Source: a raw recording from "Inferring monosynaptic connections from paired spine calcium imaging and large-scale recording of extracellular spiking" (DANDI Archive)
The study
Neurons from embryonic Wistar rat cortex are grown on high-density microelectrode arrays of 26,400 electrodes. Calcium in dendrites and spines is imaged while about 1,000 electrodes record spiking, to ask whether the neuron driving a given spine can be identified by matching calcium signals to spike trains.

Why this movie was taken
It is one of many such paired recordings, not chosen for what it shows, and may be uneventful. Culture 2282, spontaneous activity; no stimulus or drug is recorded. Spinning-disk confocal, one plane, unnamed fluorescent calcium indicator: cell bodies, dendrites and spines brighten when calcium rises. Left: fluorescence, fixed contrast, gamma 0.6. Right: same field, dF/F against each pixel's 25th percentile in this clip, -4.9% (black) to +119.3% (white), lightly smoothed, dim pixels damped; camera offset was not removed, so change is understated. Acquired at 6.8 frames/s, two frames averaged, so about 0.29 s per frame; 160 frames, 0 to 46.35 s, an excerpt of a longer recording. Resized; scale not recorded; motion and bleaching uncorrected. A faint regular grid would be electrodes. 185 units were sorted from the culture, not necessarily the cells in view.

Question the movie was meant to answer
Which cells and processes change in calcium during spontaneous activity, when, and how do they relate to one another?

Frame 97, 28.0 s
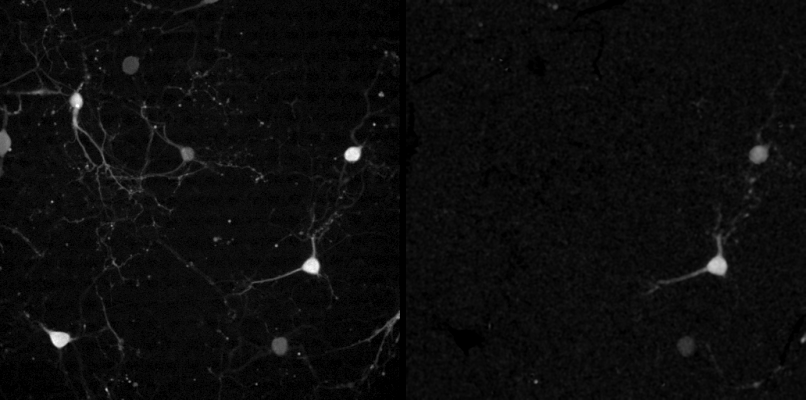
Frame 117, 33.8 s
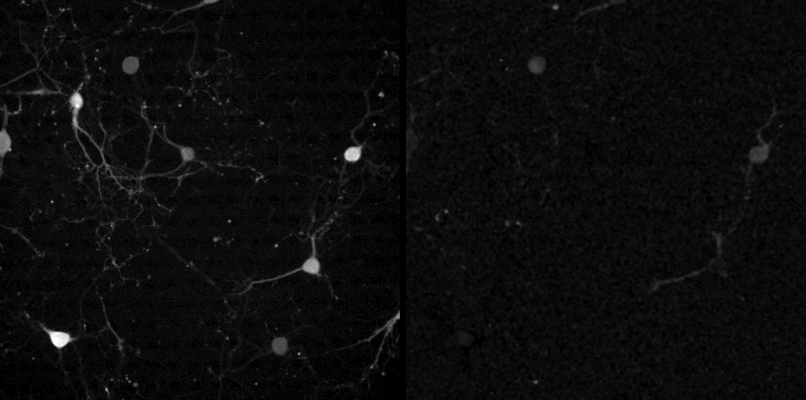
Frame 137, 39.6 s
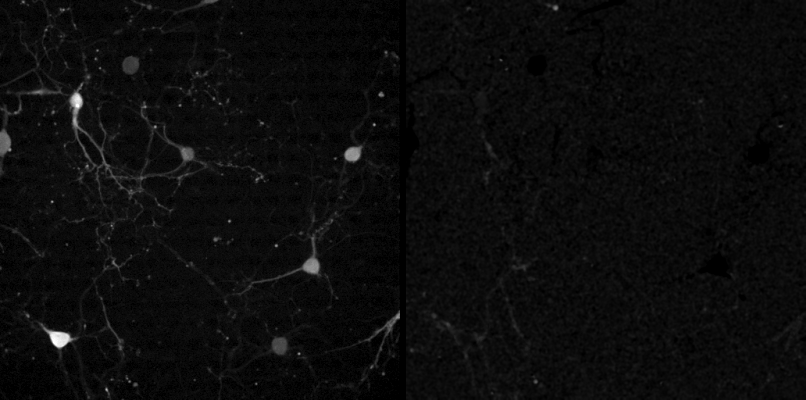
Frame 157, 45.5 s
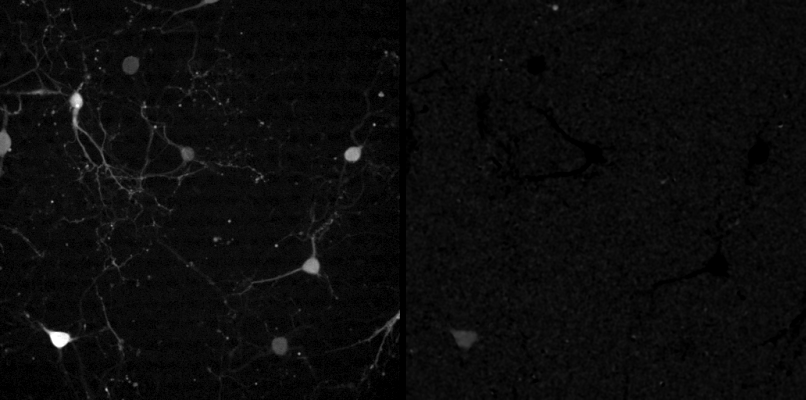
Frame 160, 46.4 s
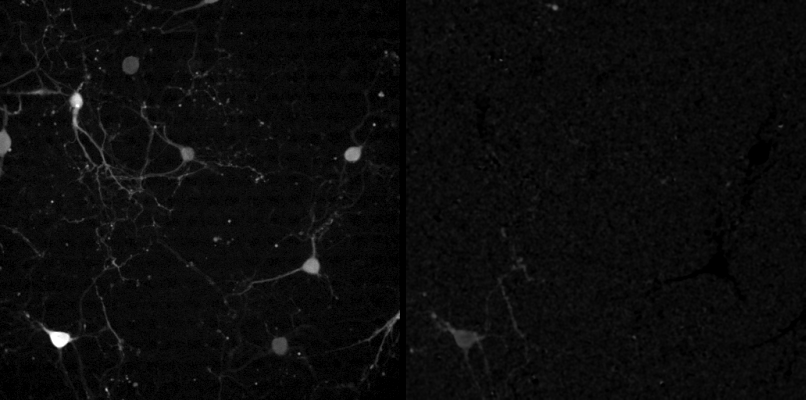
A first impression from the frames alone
After about 30 s the lower-left neuron tends to activate one frame before the upper round neuron. The notes give paired onsets (lower-left, then upper round) at 30.3/30.6, 33.2/33.5, 36.1/36.4, 37.3/37.6, 39.6/39.9, 41.1/41.4 and 42.0/42.6 s. The onsets coincide at 34.4, 38.5 and 44.9 s, and the order reverses at 45.8/46.1 s. Earlier the order was mixed: upper round first at 12.0 and 28.3 s, coincident at 17.8 and 22.2 s. The summary found no consistent lag over the whole clip, which could hide a lead that emerged late, after the pair stopped bursting strongly. A lag of up to 0.3 s is long for one synapse. Inference: a relay through unseen neurons, or a shared drive that reaches the lower-left cell's threshold first. The onsets were scored by eye and picked after viewing, so the pattern may be chance.

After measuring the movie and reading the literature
A late head start, not separable from chance
Late in the movie one neuron in a rat cortical culture lit up about a third of a second before another in 7 of 12 events, but over the whole clip a run like this arises by chance too often to claim that it leads or drives the other.

The tests that would decide this could not be run: the full 1,800-frame recording, its unaveraged frames and the sorted units for these two cells were not available. The clip holds 320 raw frames averaged in pairs.

The first reader saw the lower-left neuron (LL) begin, after about 30 s, to fire one frame before the upper round neuron (UR). The timing is in the pixels. LL plainly precedes UR in frames 115/116 and 142/143. Of 12 UR events after 30 s, LL came first in 7, tied in 3 and followed in 2; before 30 s, 4, 9 and 1 of 20. The paired late lag has a median of 0.29 s. Swapping compartments keeps the order, so indicator kinetics are not the cause. Most leads fall between 33 and 42.5 s, and the last two UR events are a tie and a reversal. The two cells had not stopped bursting; others had.

Whether this is more than chance is where the evidence divides. For a real change: the late window alone is significant; corrected for choosing the window, the circular scan gives 0.04-0.09 against UR's soma; a shift from ties to leads gives p 0.017 for LL's branch and UR's soma; and this is the only such run among 30 ordered pairs in the field. Against: the scan gives 0.15-0.32 against UR's dendrite; the tie-to-lead change is 0.08-0.20 in the other three pairings; late and early lead fractions do not differ (Fisher 0.23-0.32); and a run as strong appears somewhere in the clip in 18-42% of shuffles of LL's own intervals. Runs as long occur between arbitrary ROIs in both other movies.

A recheck went against part of my first reading. Early on, LL and UR coincide more than expected (9 of 20 against 4.6, p 0.03), so they are not independent, and the late rhythms are not shown to match. I withdraw that mechanism. Some coupling probably exists; a change in order is unproven.

Neither proposed mechanism is supported. LL's late asymmetry also appears against two cells that fire with UR, which argues against a private relay. Shared drive fits the early coincidences but not a late-only lead, and its threshold cannot be seen. Averaging at 0.29 s could turn smaller offsets into ties or one-frame leads, and choosing the epoch after viewing favours finding a run.

If real, it would resemble state-dependent burst propagation in cortical cultures (PMC4815764). The record does not report it, and the source paper was not found. I judge a selected run most likely, at about 60%.

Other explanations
1. Real, transient change of recruitment order, LL moving from coincident to early in shared events (about 30%). For: early ties above chance for branch/UR soma, suggesting shared events; tie-to-lead change p 0.017; late asymmetry also against the left-edge cell (0.47) and the right upper cell (0.74), which fire with UR (r 0.86, 0.79 late). Against: other three ROI pairings p 0.08-0.20; any-window p 0.18-0.42; late lead counts against the edge cell are 6 of 12 with 4 lags (p 0.30) and against the right upper cell 4 of 7 (p 0.23).
2. Shared drive reaching LL's threshold first (about 6%; a mechanism for rival 1). For: early coincidence. Against: no lead early. No locking of LL to the listed network peaks was found (late R 0.18, p 0.69), but UR also fails this test (R 0.43, p 0.14), so it is not a valid negative. Threshold cannot be tested here.
3. Relay or directed link from LL to UR (about 3%). Against: similar asymmetry toward other cells; 0.29 s frames cannot resolve it.
4. Artefact of acquisition or kinetics (about 1%). Swapped compartments keep the order. Averaging two raw frames can turn a smaller offset into a tie or a one-frame lead, but a constant effect would not appear only late (inference).

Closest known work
Nearest: PMC4815764 (Yada 2016; passages opened): rat cortical cultures on a CMOS array; similar burst propagation patterns occur in succession, so recruitment order is state-dependent. Same: an order that persists for a while, then changes. Differs: subpopulation spiking at high time resolution. If rival 1 were true, only the single imaged cell would be left as new.
PMC5567348 (Pasquale 2017; passages opened): major leader sites recruited early in bursts, stable over 15 h recordings, several propagation clusters per culture. Differs: stable leaders, whereas LL's lead is brief.
PMC6554329 (passages opened): bursts begin at several competing initiation zones, which sets recruitment order. Differs: network-wide electrode ranks.
PMC3704672 (Leader neurons; abstract opening only in checks, not opened): cells that consistently fire earliest.

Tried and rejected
Rejected: soma/dendrite kinetics as the cause (ROIs swapped); saturation (unsaturated branch gives the same order); one particular onset threshold.
Rejected after rechecking: my own claims of random early phase and matched late rhythms.
Inconclusive: locking to array-wide peaks, because UR fails it too and the alignment of peak times to frames was not verified.
Could not be run: onsets at 6.8 frames/s, the rest of the recording, the sorted units for these cells.

